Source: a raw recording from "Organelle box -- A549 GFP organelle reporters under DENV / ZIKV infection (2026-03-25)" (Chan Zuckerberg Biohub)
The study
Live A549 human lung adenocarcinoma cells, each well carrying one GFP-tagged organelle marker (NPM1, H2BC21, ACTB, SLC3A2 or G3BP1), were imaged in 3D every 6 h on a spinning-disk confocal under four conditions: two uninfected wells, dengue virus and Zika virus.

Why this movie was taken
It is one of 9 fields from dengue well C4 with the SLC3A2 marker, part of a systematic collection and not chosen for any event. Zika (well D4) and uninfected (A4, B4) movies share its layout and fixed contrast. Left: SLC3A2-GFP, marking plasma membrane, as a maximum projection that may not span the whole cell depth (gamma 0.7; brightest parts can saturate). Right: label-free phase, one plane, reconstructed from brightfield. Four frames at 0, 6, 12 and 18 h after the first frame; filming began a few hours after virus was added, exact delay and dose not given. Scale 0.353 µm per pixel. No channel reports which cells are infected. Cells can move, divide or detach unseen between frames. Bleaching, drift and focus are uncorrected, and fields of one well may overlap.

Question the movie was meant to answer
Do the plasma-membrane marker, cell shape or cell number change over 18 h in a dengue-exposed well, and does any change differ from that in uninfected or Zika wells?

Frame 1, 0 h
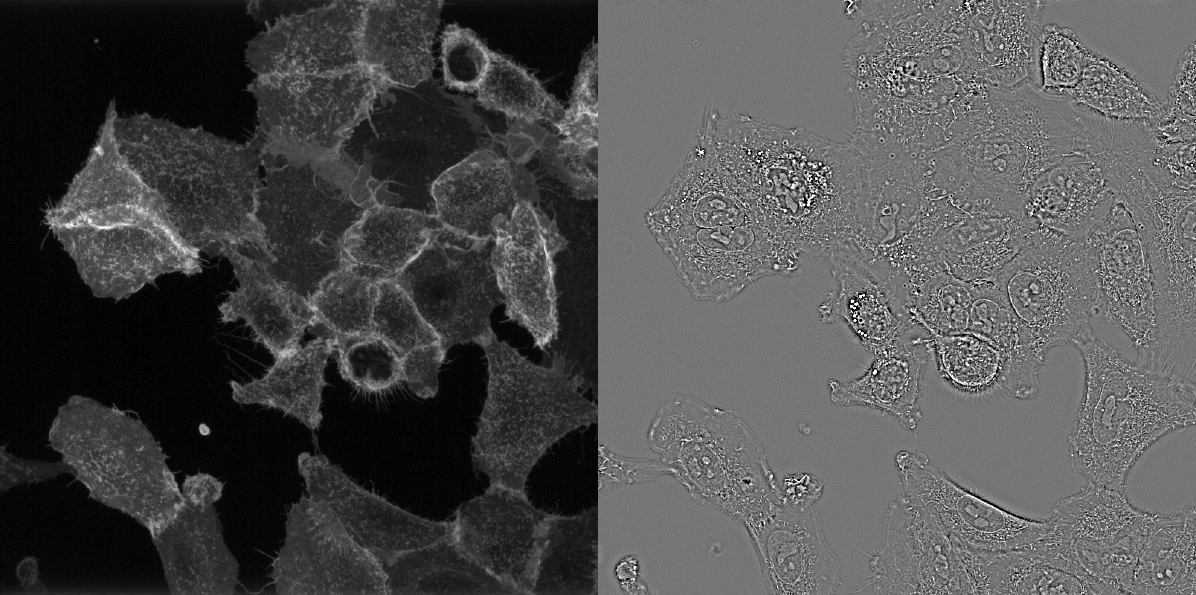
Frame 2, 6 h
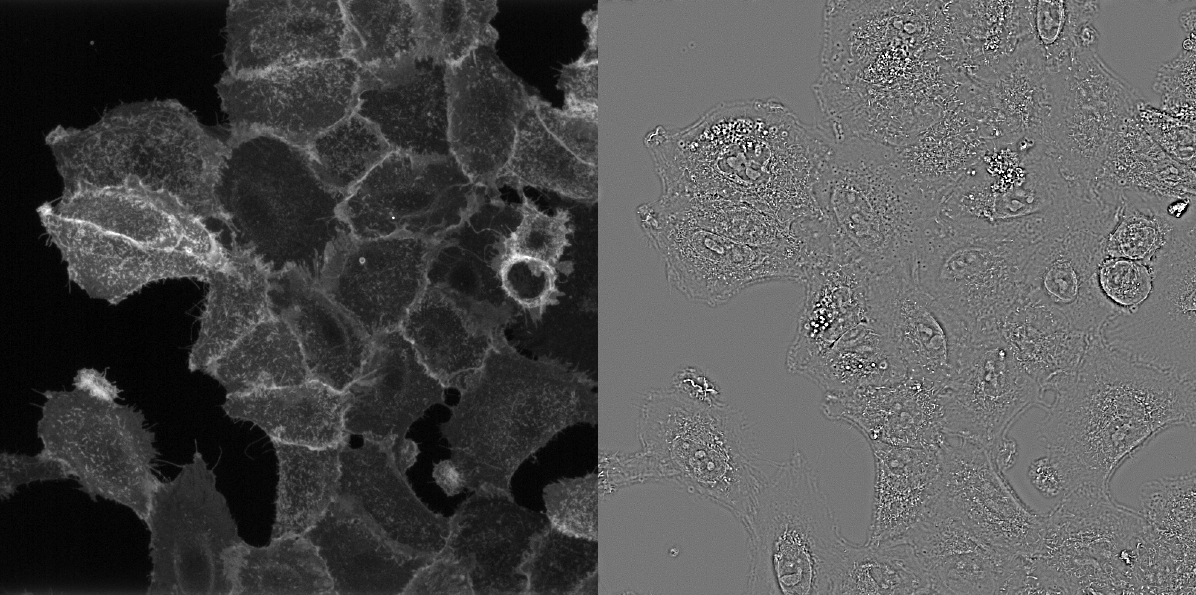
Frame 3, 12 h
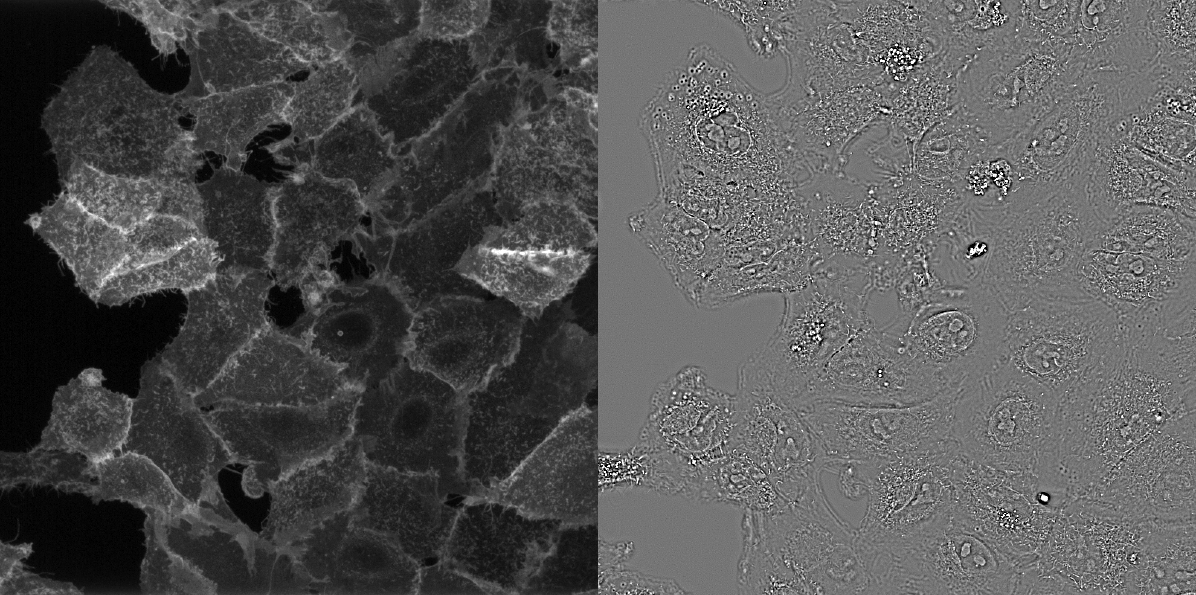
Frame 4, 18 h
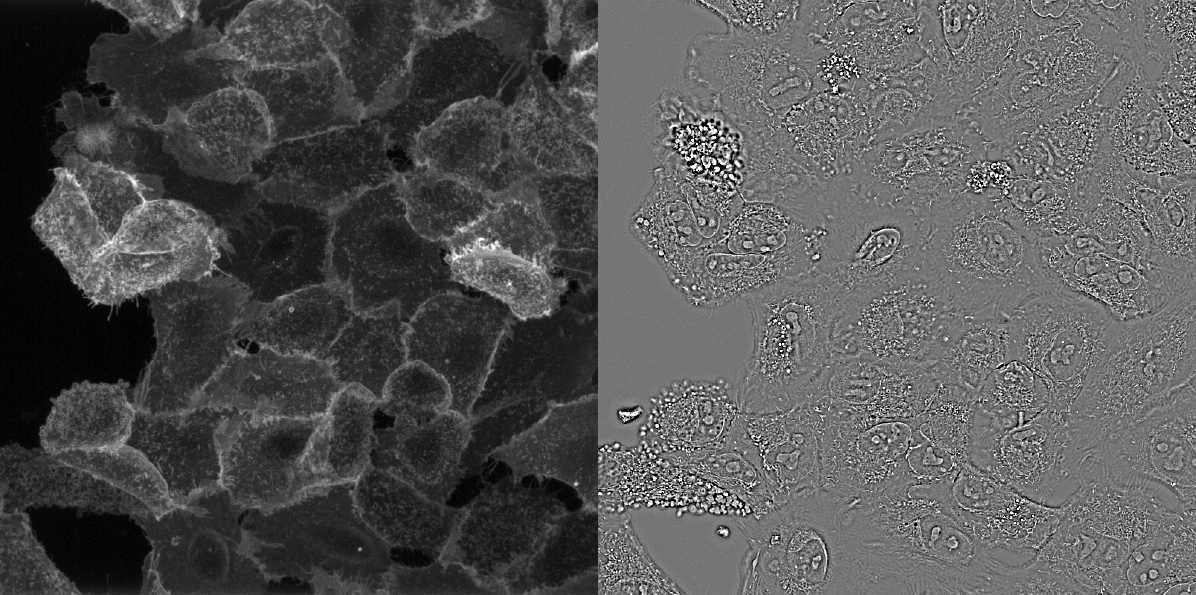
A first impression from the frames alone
A droplet-rich cell at the free edge collapses into a granular mass while its attached neighbours stay spread. Frames show: a broad cell with a cluster of refractile granules beside its nucleus seems traceable from 0 to 12 h. At 18 h a dense granular mass lies near its site, with a compact SLC3A2 starburst and thin membrane remnants. The dense phase body looks larger than the bright SLC3A2 centre, so membrane marker and refractile content may have separated. Established: detaching or dying cells retract, fold their membrane and bleb. Inference: this may be early death or strong contraction. Dengue, lipid or vacuole overload and ordinary turnover remain possible, and the 6 h gap hides the sequence.

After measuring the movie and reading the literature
Flat cell contracts, leaving membrane flaps behind
Between 12 and 18 hours one flat lung cell (1 seen, in 6 movies) appears to have pulled into a compact heap of shiny granules with thin flaps of membrane left where it had been spread; this may be early cell death or a contraction it could recover from, and it cannot be blamed on the dengue virus.

What cannot be tested comes first: there is no death marker, no infection readout, no z-stack and no frame after 18 h. The finding is 1 cell, in 1 of 6 movies.

The event is visible. A broad cell at the free edge, with refractile granules beside a nucleus with large nucleoli, can be followed by eye from 0 to 12 h, covering about 1400-1600 µm2. At 18 h its site holds a compact granular body of at most 482 µm2 with no visible nucleus. A 99 µm2 SLC3A2 starburst lies inside one part of it, and thin membrane flaps occupy ground the cell had covered. The touching bright cells stay spread. Bleaching and GFP saturation do not explain it. Phase contrast is highest at 18 h in all six movies, so some of the stronger granularity may be general; the change of shape is not.

Contraction of this cell in place is the best reading (about 85%). Whether it was dying is close to open. For death, apoptotic cells, including influenza-infected A549, retract and leave thin membrane footprints inside their former outline (PMC12528690), and the flaps here look similar. Against it, all 6 of the 6 rounded granular or blebbing cells I cropped with later frames have a spread cell at their site next time. They were chosen by eye and come from dengue, Zika and uninfected wells. The clearest, in this same well, goes from spread to bleb-covered to flat. Rounding can store surplus membrane as blebs (PMC4807848), and some cells recover from profound blebbing (PMC10329692). The target differs in its hidden nucleus and lack of clear GFP-ringed blebs, but a texture measure did not confirm the second difference. I put death at about 45% and reversible contraction at about 40%.

Separation of marker from contents cannot be decided. Packed membrane should brighten throughout, yet outside the starburst GFP (0.093-0.114) is about what it was when spread (0.097). Loss of marker would give that, and so would a projection that misses the upper cell. The starburst itself could be shaped by projection; the contraction, seen in both channels, is hard to produce that way.

Replacement by another cell is less likely, and mitosis does not fit. Dengue cannot be credited: the full combination was in 0 of 5 other movies, looser masses occur in dengue field 4 and in Zika field 8 from its first frame, and there is one dengue well. Two other cells in this field are bleb-covered at 18 h.

No source paper reports it. What is new is at most one similar-looking cell under another virus.

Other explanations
1. Reversible contraction or blebbing with surplus membrane stored in blebs, about 40%. For: 6 of 6 cropped cells look spread afterwards; bleb-like storage on rounding is published (PMC4807848); retraction in a living cell could also leave flaps. Against: no visible nucleus and no clear GFP-ringed blebs, both judged by eye. 2. A second cell or debris on the site while the original moved away, about 12%. For: 6 h gap; a dim spread cell now occupies ground to the north-east. Against: that cell has GFP 0.069 rather than 0.097, no droplet cluster and a different nucleolus. 3. Mitotic rounding, under 5%: rounded smooth-edged cells elsewhere are GFP rings with a dark centre. 4. Dengue effect as the cause of any of the above: not testable; one well, one event, no infection readout, and a looser dim granular mass is in Zika from the first frame. 5. Separation of marker from contents: cannot tell. Membrane packed into a third of the area should brighten throughout; outside the starburst it did not (0.093-0.114 against 0.097), and the 18 h box sum (768, partly neighbours) is below the 12 h cell sum (1372). A maximum projection does not conserve signal, may omit the upper cell, and includes the dim neighbour, so loss and missed depth look alike.

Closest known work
Nearest: PMC12528690 (passages read): apoptotic cells retract and leave thin membranous footprints on the substrate within the original cell boundary, in several cell types and in A549 19-24 h after influenza infection. Same: contraction, flaps in place, A549. Different: death shown by annexin, faster imaging, influenza or drugs, not SLC3A2 or dengue. Left as new: at most one similar-looking cell in a dengue-exposed well, plus an unexplained partial starburst. PMC4807848 (passages read): rounding stores excess surface as bleb-like protrusions; supports the reversible rival. PMC10329692 (passages read): neuronal cells recover after profound blebbing. PMC6249643 (passages read): label-free rounding and blebbing in vaccinia-infected HeLa; other virus. PMC9640912 (passages read): live dengue reporter in U2OS, signal from about 8 h; no such collapse in the passages returned. PMC2045667 (passages read): dengue in A549, stress response at 24 h, discusses apoptosis; not retraction imaging. PMC9047449 (passages read): quantitative-phase signatures of apoptosis and necrosis; no membrane marker or virus.

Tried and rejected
Automatic collapse count by local texture: s>35 merged ordinary granular cytoplasm; s>60 still picks blebbing and crowded cells, so no rates are compared. Drift from a floating speck: not usable, lost after 6 h. GFP fine texture (band SD/mean) did not separate the mass from blebbing cells (0.164 against 0.167-0.248), so absence of rings is a visual judgement. Automatic GFP of mass minus starburst (0.176) included the bright neighbour and was replaced by hand boxes. An earlier draft put death at 60%; the re-spreading count (6 of 6 cropped cells) lowered it.

